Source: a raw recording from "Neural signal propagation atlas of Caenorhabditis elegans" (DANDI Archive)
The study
The authors activate single head neurons of immobilized, awake C. elegans one at a time with a cell-sized two-photon spot, usually about every 30 s, while imaging calcium across the head, to ask how activity propagates between neurons and how this compares with the anatomical wiring.

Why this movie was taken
It is one excerpt of many such recordings, not chosen for what it shows, and may be uneventful. The animal is an L4 larva (worm 83, strain AML462, wild-type background) with nuclear GCaMP6s (brighter with more calcium) and the light-activated actuator GUR-3/PRDX-2 throughout its neurons. Left: fluorescence; small spots are neuronal nuclei, much larger blobs probably not neurons. Right: dF/F against the first 7 s, orange up, blue down, saturating at +/-99%, each frame averaged with the one before. Each frame is a maximum projection of about 25 spinning-disk planes, 2 volumes/s, 0 to 59 s, so depth is lost. One listed pulse, aimed at SMDDL, lasts 7.4 to 7.9 s; a ring marks the aim from 3 s before, red during it. A green ring also appears in the last supplied frame, with no second pulse listed. A flash only during the pulse can be laser artefact; movement gives paired orange and blue edges. Motion and bleaching are uncorrected; orientation may be rotated or mirrored; scale unknown.

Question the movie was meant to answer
Does calcium change in the targeted neuron or in other head neurons around the stimulation, and if so where and when?

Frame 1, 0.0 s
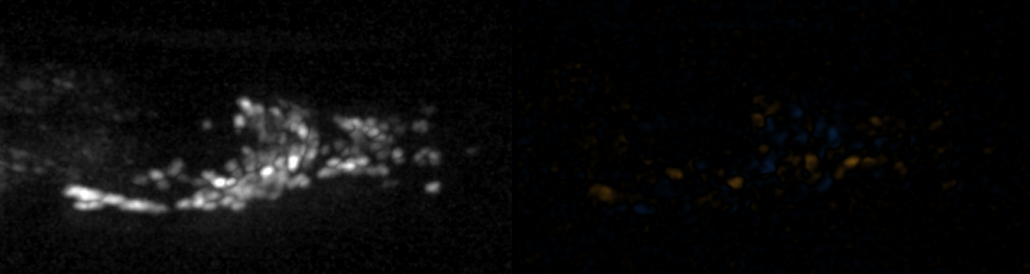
The head nervous system of this L4 worm is resting at its pre-stimulus baseline, with only weak, scattered calcium differences among its neurons. GCaMP6s in the nuclei marks the cell bodies. The sparser nuclei probably belong to the anterior ganglion near the nose, and the dense mass to the ganglia behind the nerve ring, whose synaptic neuropil carries no nuclear label. The chain of nuclei trailing back along one edge is probably the retrovesicular ganglion and ventral cord, and the diffuse haze behind the head is probably gut autofluorescence.

In other work, SMDDL is known as a cholinergic motor neuron that drives dorsal head bending and exchanges signals with head interneurons and motor neurons. Light acting through GUR-3/PRDX-2 should depolarize it. Signals could then spread through chemical synapses, gap junctions or released peptides, and nuclear GCaMP would report each partner's calcium with some lag and smoothing.

Some nuclei sit modestly above and others below their own average over the first 7 s, with no shared direction across the head. This fits ongoing spontaneous activity in an awake animal, although slight tissue shifts could produce some of the neighbouring opposite-sign patches. Raw brightness also depends on expression and overlap in depth, so the brightest nuclei need not be the most active.

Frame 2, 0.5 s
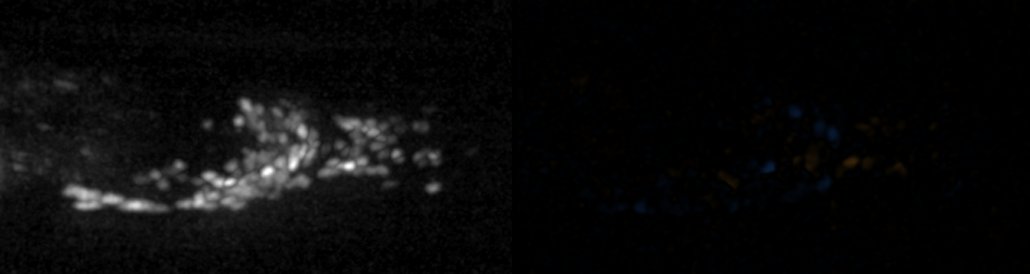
The head neurons stay at their resting baseline, and no neuron or group switches on in this half second. The clearest difference is at the rear of the ventral chain, where the brightest nuclei dim. A small nucleus above the chain also changes from an elongated to a rounder profile, and the gut haze shifts as well. Nuclear GCaMP6s usually takes seconds to clear after calcium falls, so a drop this quick, shared with tissue that is probably not neuronal, more likely reflects a slight body or focus shift than neurons falling silent together.

A few nuclei behind the nerve ring remain slightly below their baseline, while some near the ring and toward the nose remain slightly above it. These may be slow spontaneous calcium differences, but each dF/F frame shares data with the one before, so their persistence is weak evidence. The overall fading of the dF/F pattern likewise fits averaging and suggests that much of the initial scatter was noise or movement.

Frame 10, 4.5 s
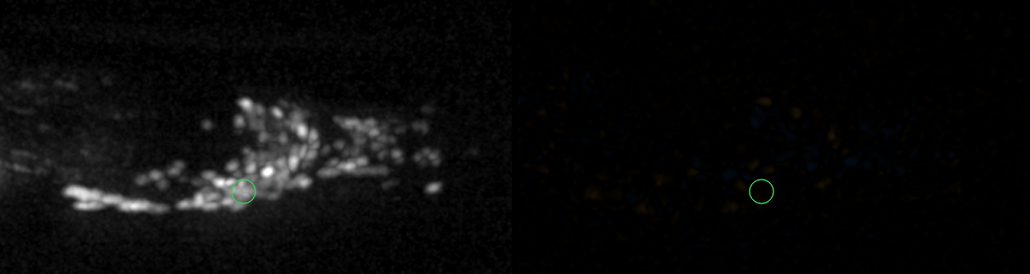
Several head neurons switch on spontaneously before any light is delivered, while SMDDL stays quiet. A nucleus just behind the brightest one in the dense mass about doubles its brightness between 2.0 and 3.5 s and then holds that level. A pair of nuclei beside the nerve ring, and the farther of two ventral nuclei ahead of SMDDL, brighten by roughly a third to a half over the same seconds. The head hardly moves meanwhile, so calcium entry explains these gains better than a tilt or focus shift. They look modest in dF/F only because they happen inside the reference period.

Some neurons go the other way: the ventral nuclei just ahead of the nerve ring fade from about 2 s. Opposite slow changes in different cells are what an awake, spontaneously active head network would show.

The green ring now marks SMDDL, on the ventral side of the crowded ganglia behind the nerve ring. Its nucleus shows no clear change, though neighbours overlap it in depth. The rear ventral chain is not persistently dim, which supports reading its earlier drop as movement.

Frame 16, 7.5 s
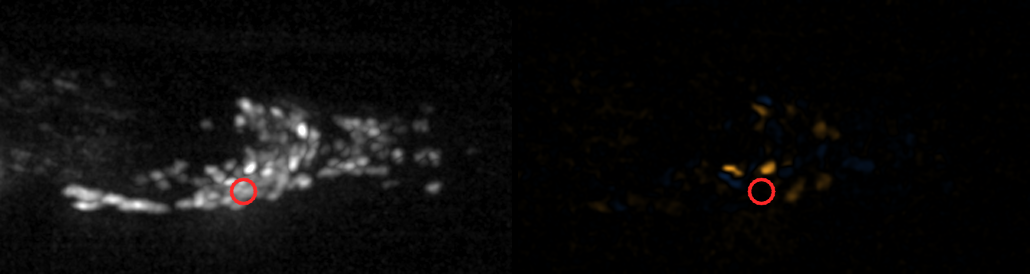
Several head neurons go on activating before the pulse, so these changes are not responses to light. The nucleus just dorsal of SMDDL, which had already doubled by 3.5 s, makes a second climb from about 5.5 s and is more than three times its starting brightness by 7.5 s. Two nuclei ahead of SMDDL and the pair near the nerve ring rise more weakly over the same period. Sustained gains without a matching dark edge fit spontaneous calcium entry, perhaps in loosely co-active neurons. The ventral nuclei just ahead of the nerve ring keep fading, also before any light.

Movement also begins near 6.5 s: paired gains and losses put the dorsal-edge nuclei inward and those behind SMDDL dorsally, as if the tissue is being squeezed, probably by muscle or pharynx.

The pulse has now begun, yet SMDDL shows no clear rise. This is too early to judge, given nuclear lag and frame averaging. The faint haze ventral of it is probably scattered laser light.

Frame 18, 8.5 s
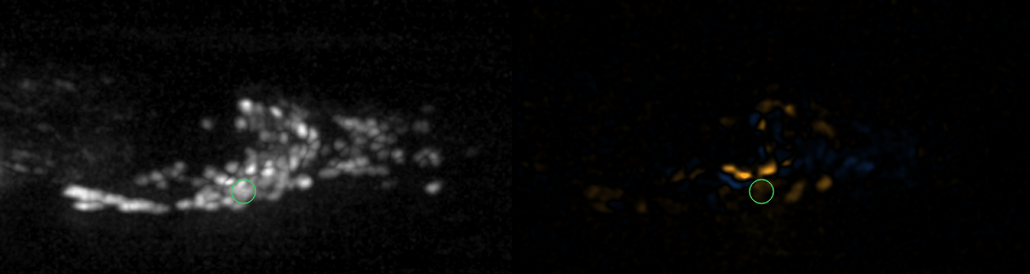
SMDDL flashes with the laser and gives no more than a hint of calcium entry yet. Fluorescence inside the ring jumps by about a quarter at 8.0 s and falls back to roughly a tenth above its pre-pulse level at 8.5 s, as the ventral haze disappears. The dF/F frame at 8.5 s still looks stronger only because it averages in the flash. Targets in other worms of this dataset also flash during the pulse and drop back before any calcium signal builds, so most of this is probably scattered or directly excited light. The small remainder could be the start of depolarization through GUR-3/PRDX-2, or overlap with moving neighbours.

No neuron clearly joins in because of SMDDL. The raised nucleus dorsal of it dips with the nerve-ring pair at 8.5 s, while the farther nucleus ahead keeps brightening; all were active before the light. The ventral nuclei toward the nose go on fading, as they did before the pulse. Behind SMDDL the tissue jumps dorsally at 8.0 s and is mostly back by 8.5 s, although the averaged paired gain and loss persists.

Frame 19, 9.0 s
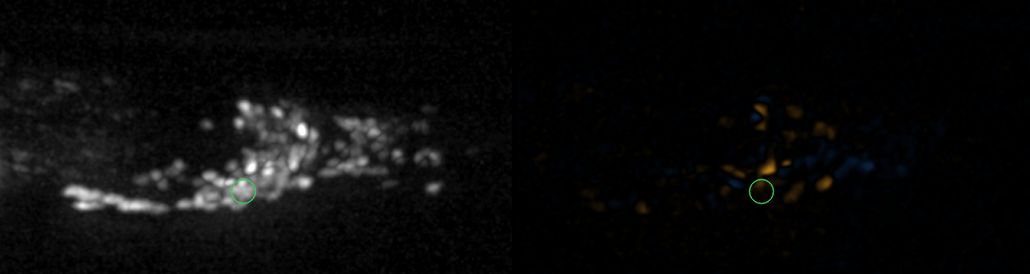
SMDDL does not yet build a calcium response. About 1 s after the light, fluorescence in the ringed area sits only slightly above its pre-pulse level, as it did at 8.5 s, with the gain concentrated on the dorsal side next to the already raised neighbour. This is probably the first dF/F frame free of pulse data, so the laser flash has gone and what remains is small. It could be the first calcium entering the target, reported slowly by nuclear GCaMP6s, or an overlapping neighbour.

The displaced tissue behind SMDDL is back in place, and its paired gain and loss weaken and shorten, which fits relaxation after a brief muscle or pharyngeal squeeze. Nuclei at the dorsal edge instead form new opposite-sign pairs, so the head is still shifting there.

The nucleus dorsal of SMDDL, the two ahead and the nerve-ring pair stay raised, outlasting that displacement, which favours real calcium activity that began before the light. Ventral nuclei toward the nose remain low. No neuron is clearly recruited by SMDDL.

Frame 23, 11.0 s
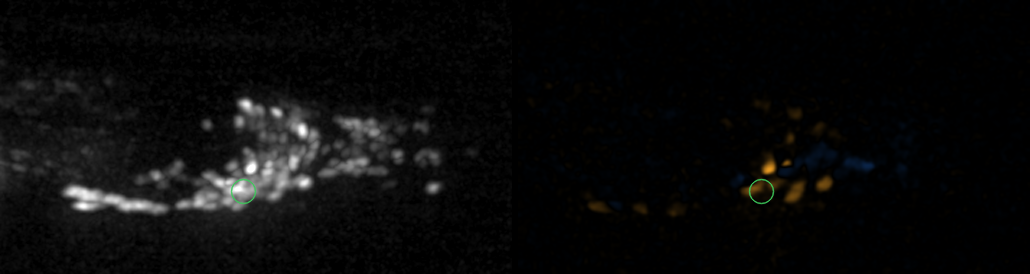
SMDDL, or a neuron overlapping it, now starts a real calcium response. The gain along the dorsal and rear side of the ring appears at 9.5 s, under 2 s after the light, and steepens through 10.5 to 11.0 s. A build this late cannot be scattered laser. In another worm of this dataset a target also flashed, fell back and then climbed over the next few seconds, as expected if light acting through GUR-3/PRDX-2 lets calcium in and nuclear GCaMP6s reports it late. The gain is off-centre, however, so an adjacent nucleus remains possible.

A second, weaker gain begins on the front-dorsal side of the ring.

The paired edges behind SMDDL vanish by 9.5 s and those at the dorsal edge by about 10 s, so most of the squeeze has relaxed. The two nuclei ahead and the dorsal neighbour stay high; all began before the pulse, so input from SMDDL cannot be separated from their ongoing activity. Patches along the ventral chain rise weakly. The nerve-ring pair starts to come down, while nuclei just ventral of it and toward the nose are already below baseline.

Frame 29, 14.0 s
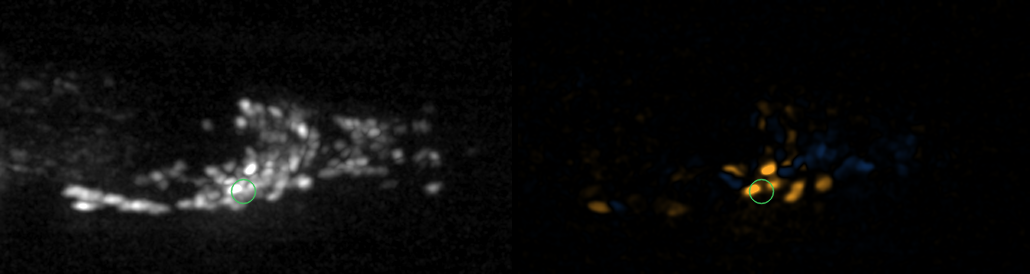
SMDDL, or a neuron overlapping it, loads with calcium 3 to 6 s after the light. The patch on the rear-dorsal side of the ring reaches half its displayed rise at about 11.5 s and is at the display ceiling by 13 to 14 s. A second nucleus on the front-dorsal side, on the other side of the aim, climbs steadily about 2 s behind it. It could be the true target, a cell touched by the same light, or a follower of SMDDL. Around 12.0 s the dorsal neighbour dips and recovers, probably through a brief focus shift, while the ringed gain keeps rising, which favours calcium entry.

The dorsal neighbour and the two nuclei ahead end higher than at 11 s, but their rises predate the pulse. A nucleus low in the rear ventral chain also brightens strongly, although a neighbour ahead of it dims, so a shift along the chain is possible.

The nerve-ring pair now falls clearly, one member by about a third since 11.5 s. This could be its spontaneous transient ending or inhibition. At 14.0 s, paired edges behind SMDDL signal renewed tissue displacement.

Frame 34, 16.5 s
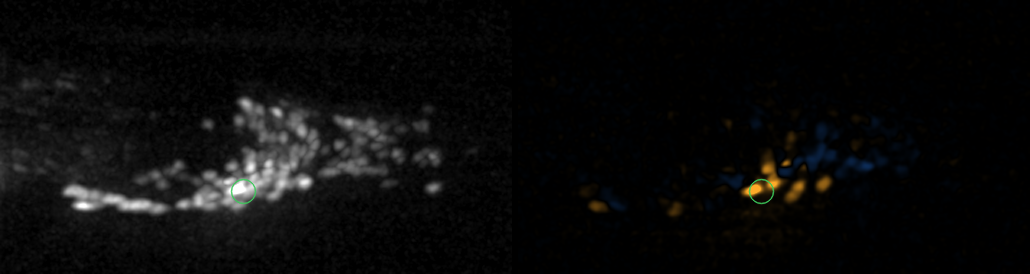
SMDDL, or the neuron overlapping it, stays loaded with calcium about 7 to 9 s after the light. Its rear-dorsal patch is at the display ceiling, so a hidden rise or fall in its core cannot be excluded, but the gain still spreads into the ring. The front-dorsal nucleus keeps climbing and nearly joins it, so at least one cell beside the aim has been gaining calcium steadily since the pulse. Light spilling into it, input from SMDDL or spontaneous activity could each explain that.

The dorsal neighbour dips at 15.0 s as the positive edge behind SMDDL disappears and the tissue settles back, so movement contributes to that drop. The two nuclei ahead stay raised.

The nerve-ring pair continues to lose calcium: one member is now about 40 percent below its level at 9 s, and the other is also well down. The head has moved too little sideways to explain this, so these cells are probably leaving the active state they entered before the pulse. A nucleus behind SMDDL dims in parallel, without a lasting displacement of its tissue.

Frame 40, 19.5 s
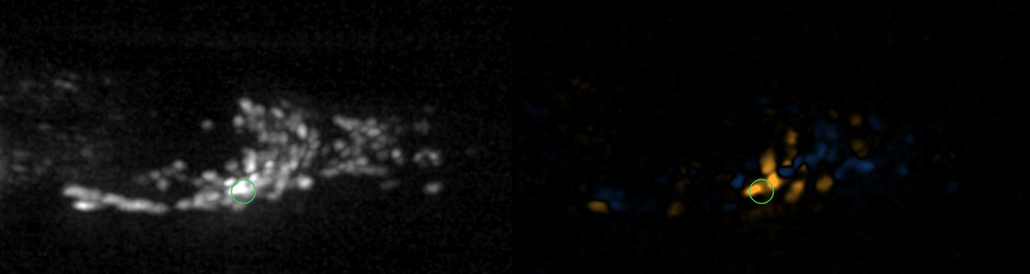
SMDDL, or the neuron overlapping it, stays calcium-loaded about 9 to 12 s after the light. The rear-dorsal patch is still at the display ceiling, so its flatness does not prove that entry balances clearance. The front-dorsal nucleus reaches its own ceiling by about 17.5 s, several seconds after the first patch did.

A new neuron now joins. An isolated nucleus on the dorsal side ahead of the nerve ring, flat until about 16 s, begins a slow rise at 16.5 to 17 s and keeps climbing. Its start, about 9 s after the pulse, fits slow polysynaptic or peptide signalling, but one trial cannot separate this from spontaneous activity.

The dorsal neighbour strengthens until 17.5 s, fades at 18.0 to 18.5 s, then recovers by 19.5 s, with a weaker nucleus farther dorsal. Many nuclei flicker together from frame to frame, so these short dips are probably a recurrent small tilt or focus shift. They say little about coupling to SMDDL.

The two nuclei ahead stay raised, slightly weaker by the end, and the nerve-ring pair continues to fall.

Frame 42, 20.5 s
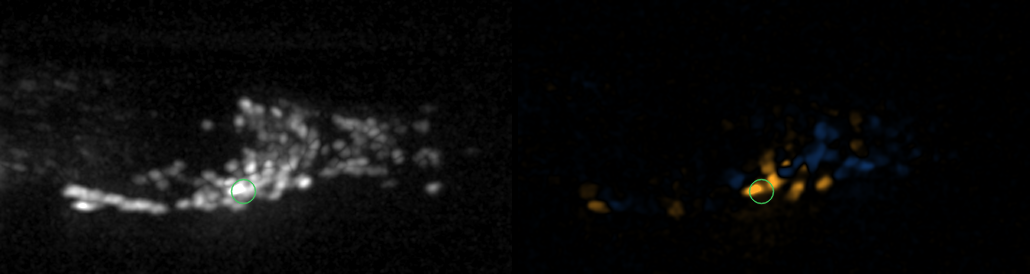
SMDDL, or the neuron overlapping it, stays calcium-loaded about 12 to 13 s after the light. Its rear-dorsal patch and the front-dorsal nucleus are both at the display ceiling, and the less saturated parts of the ring are at most slightly brighter. There is no sign of decay. This is long for a half-second pulse and probably needs continued calcium entry, though the frames cannot say whether GUR-3/PRDX-2 signalling or the cell's own activity supplies it.

The dorsal neighbour fades and shrinks again by 20.5 s, together with the weaker nucleus farther dorsal, repeating their earlier shared dips. The two nuclei ahead do not fade with them: the nearer dips at 20.0 s and rebounds, while the farther ends a little brighter. Dorsal cells falling as ventral ones hold or rise fits a small tilt of the head.

The nerve-ring pair keeps losing calcium, and the anterior nucleus that began rising near 16.5 s stays above baseline, so changes outside the target continue.

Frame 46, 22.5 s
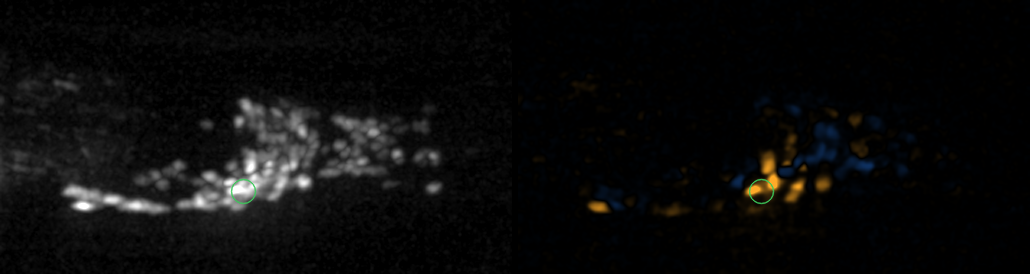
SMDDL, or the neuron overlapping it, stays calcium-loaded about 13 to 15 s after the light. Its rear-dorsal patch holds through 22.0 s, then looks slightly smaller and weaker at 22.5 s, a step no larger than the earlier flicker. The front-dorsal nucleus does not weaken with it, which again suggests a separate cell.

The dorsal neighbour rebounds from its 20.5 s dip, brightening quickly to 21.5 s and then staying high, with the weaker nucleus above it returning too by 22.5 s. The nearer nucleus ahead also brightens at 21.0 s, so the rise is not simply dorsal gain against ventral loss, and shared spontaneous activity remains possible. By 22.5 s, however, the farther nucleus ahead fades as the dorsal cells hold, so movement still contributes.

The anterior nucleus that began rising near 16.5 s climbs further, which makes a brief flicker unlikely there. It is a candidate for slow recruitment after the pulse, or for spontaneous activity. The nerve-ring pair is well below baseline.

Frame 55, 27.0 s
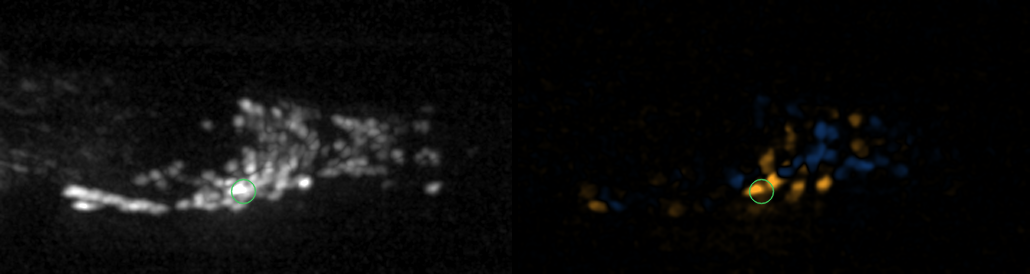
SMDDL, or the neuron overlapping it, stays calcium-loaded about 15 to 19 s after the light, and the gain averaged over the whole ring is at its highest near 27 s. The slight weakening at 22.5 s was therefore flicker, not the start of clearance. The core of the patch is at the display ceiling, so its exact peak is hidden. A response this long could be a self-sustained active state rather than the direct effect of the pulse.

The dorsal neighbour is still high at 25 s and then falls by about a quarter by 27.0 s, while the front-dorsal nucleus beside it stays bright. The farther nucleus ahead instead brightens by 23 to 24 s and stays high. Such divergence could reflect separate activity, but the dorsal neighbour's profile also becomes slanted at 24.0 and 27.0 s as the nearer nucleus ahead dims, so a recurring small body or focus shift contributes.

The anterior nucleus on the dorsal side completes its rise by about 24 s, at nearly twice its starting brightness, and holds. The nerve-ring pair has fallen to less than half of its brightness at 9 s.

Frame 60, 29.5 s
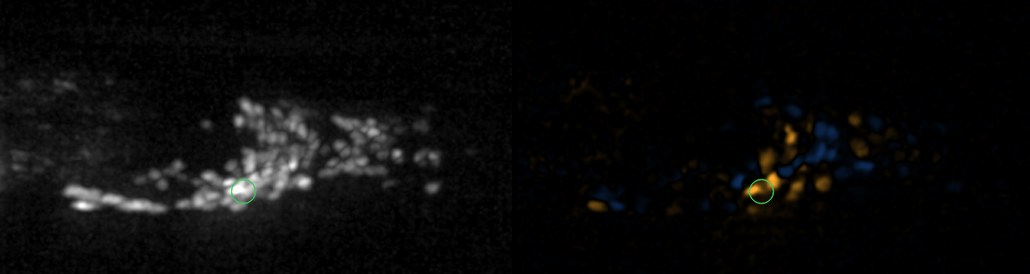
SMDDL, or the neuron overlapping it, is starting to lose calcium about 20 to 22 s after the light. Its rear-dorsal patch narrows at 28.0 s, withdraws from the middle of the ring and stays smaller through 29.5 s, and the part of it at the display ceiling shrinks by about half. This outlasts the 22.5 s flicker and fits clearance beginning to exceed entry, although the core stays too bright to follow. The front-dorsal nucleus weakens less, again consistent with a partly separate cell.

The farther nucleus ahead fades over the same period in both dF/F and raw signal. The two could share falling activity, but a slight depth shift lowering both ventral nuclei is possible.

The weaker nucleus farther dorsal brightens steadily, whereas the dorsal neighbour stays well below its level at 25 s and ends lower still. They no longer move in step, which weakens my earlier suggestion of shared activity. The nerve-ring pair remains low, and a late gain in the farther dorsal nucleus about 20 s after the pulse is poor evidence for recruitment by SMDDL.

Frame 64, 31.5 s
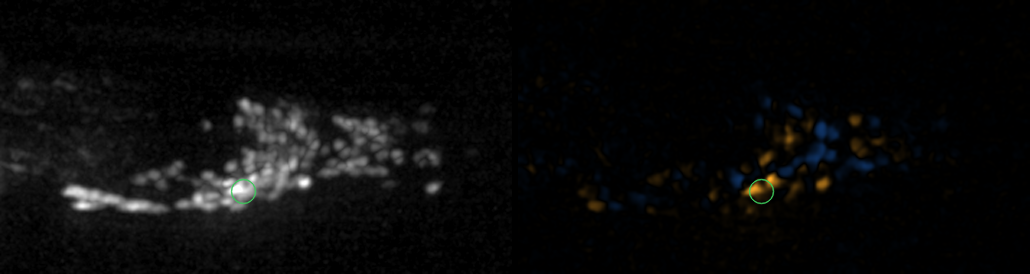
SMDDL, or the neuron overlapping it, goes on losing calcium slowly about 22 to 24 s after the light. Its rear-dorsal patch rebounds a little at 30.0 s, but by 31.5 s the gain averaged over the ring is about 30 percent below its level at 27 s, and little of the patch remains at the display ceiling. The decline that began at 28 s therefore continues beneath the flicker. The cell is still well above its resting level, so clearance is slow or calcium entry has only partly subsided. The front-dorsal nucleus weakens as well.

The dorsal neighbour shrinks to a small, slanted profile by 31.0 s and drops to its baseline, and the weaker nucleus farther dorsal fades after 30.0 s. The nearer nucleus ahead also weakens, while the farther one brightens to 30.5 s and then eases. From 31 s the whole head slips slightly tailward, with slanted profiles and small losses along the dorsal edge, so movement adds to these falls. The dorsal neighbour began fading several seconds earlier, however, which suggests that its spontaneous activity is also ending. The nerve-ring pair stays low.

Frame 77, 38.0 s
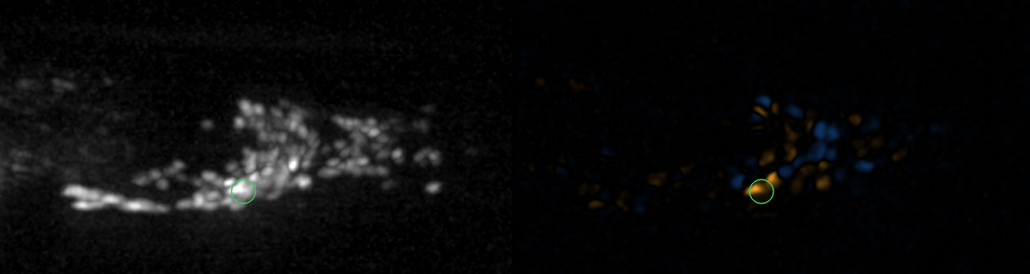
SMDDL, or the neuron overlapping it, remains raised about 24 to 30 s after the light, but clearly below its peak. The gain averaged over the ring falls to roughly 60 percent of its maximum by 34 to 36 s, the core drops off the display ceiling, and the front-dorsal nucleus dims as well. Clearance is now ahead of entry, although part of the dip is movement: the whole head sits slightly tailward from 31 to 37 s, and many ventral nuclei dim in those seconds.

The two nuclei ahead alternate: the nearer brightens at 32.5 and 35.0 s as the farther dims, and the pattern reverses at 33.5 s. Such a repeated exchange fits a small tilt or focus shift better than signalling between them. The dorsal neighbour reaches its lowest level since 2 s at 36 s and starts to recover as the head moves back.

A small nucleus dorsal of the farther one becomes weakly positive at 37 to 38 s, but paired gains and losses simultaneously sharpen along the dorsal edge, so movement could explain it. The nerve-ring pair stays low, and no further neuron clearly joins.

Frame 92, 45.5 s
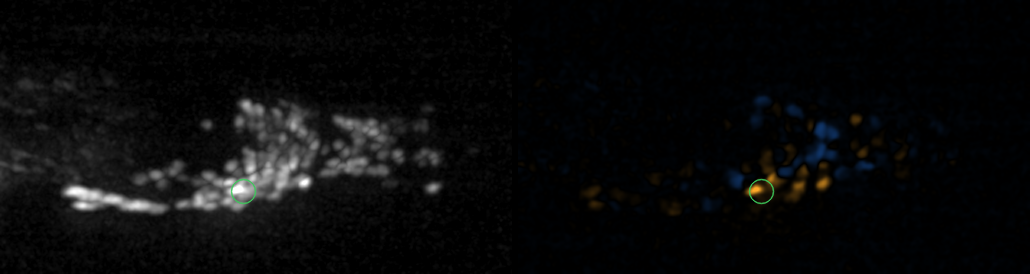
SMDDL, or the neuron overlapping it, holds a lower, still raised calcium level about 30 to 38 s after the light, at roughly two thirds of its peak. Its rear-dorsal patch softens at 42.0 s, is strong again by 43 s and keeps a bright core at 45.5 s. The fall seen before 36 s has therefore paused, partly because the head has moved back and partly, perhaps, because the cell keeps letting calcium in. The front-dorsal nucleus holds and then ends dimmer without it, which again fits a partly separate cell.

The nearer nucleus ahead weakens at 40.5 to 42 s, then strengthens and stays raised, while the farther one becomes brighter by 45.5 s in both dF/F and raw signal. The dorsal neighbour and the rear ventral chain also recover from their low point near 36 s. So general a recovery, starting as the head returns, points mainly to position, although spontaneous calcium activity may contribute.

The dorsal neighbour turns compact and slanted at 42.0 s, recovers, then fades with the weaker nucleus farther dorsal, as in earlier shifts. The sharp dorsal-edge pairs largely disappear by 39 s. The nerve-ring pair stays low.

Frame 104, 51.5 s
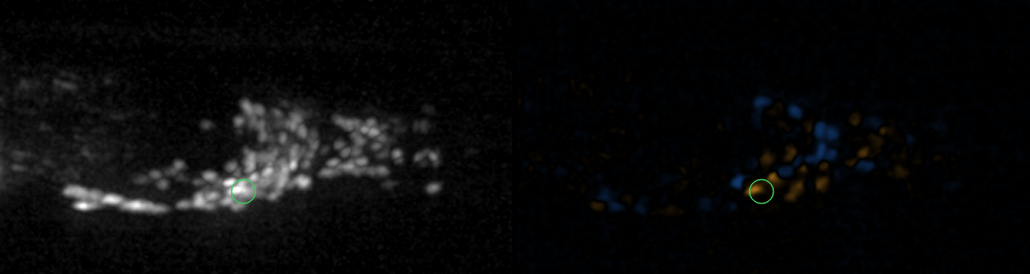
SMDDL, or the neuron overlapping it, stays raised about 38 to 44 s after the light, but its signal ends lower. The rear-dorsal patch softens by 46.5 s, partly rebounds at 49.5 s, then is clearly weaker at 51.5 s, with lower raw brightness too. Slow clearance continues, and a shift may add to it: the farther nucleus ahead follows the same dip, rebound at 49.5 s and fade, and by 51.5 s the nearer one and the front-dorsal nucleus are also dimmer.

The rear ventral chain turns from weakly positive to slightly negative by 51.5 s, and the gut haze changes pattern. So broad a loss along the ventral side, including tissue that is probably not neuronal, fits a small depth shift on top of falling calcium. Bleaching adds little, since the typical nucleus keeps its starting brightness.

At 47.5 s the dorsal neighbour turns compact and slanted as a few nuclei toward the nose brighten, probably another brief shift, since both largely reverse by 48.5 s. The nerve-ring pair stays low, and no further neuron clearly joins.

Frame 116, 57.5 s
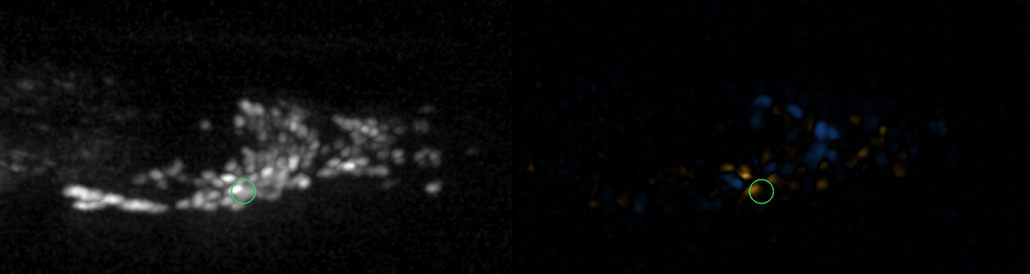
A group of neurons ahead of the nerve ring switches back on. The brightest of the ventral nuclei there, about half its early brightness since 9 s, starts to rise near 55.0 s and almost doubles by 57 s, and its neighbours brighten more gently. The dF/F view hides this, because the cell was bright during the reference period and is only returning to that level. The rise stays up while movements come and go, so calcium entry is likelier than a shift. It comes 47 s after the pulse, too late to assign to SMDDL.

SMDDL, or the neuron overlapping it, is still above rest but continues to decline. Its rear-dorsal patch rebounds at 52.5 and 54.5 s and is narrower from 55.5 s onward, which fits slow clearance. The nearer nucleus ahead fades almost to baseline by 57.5 s, and the farther one flickers and also ends weaker, so the spontaneous activity that began before the pulse may be subsiding.

Paired gains and losses behind SMDDL appear at 54.5 s, relax by 55.5 s and return at 57.5 s, probably through brief muscle or pharyngeal squeezes. The nerve-ring pair remains low.

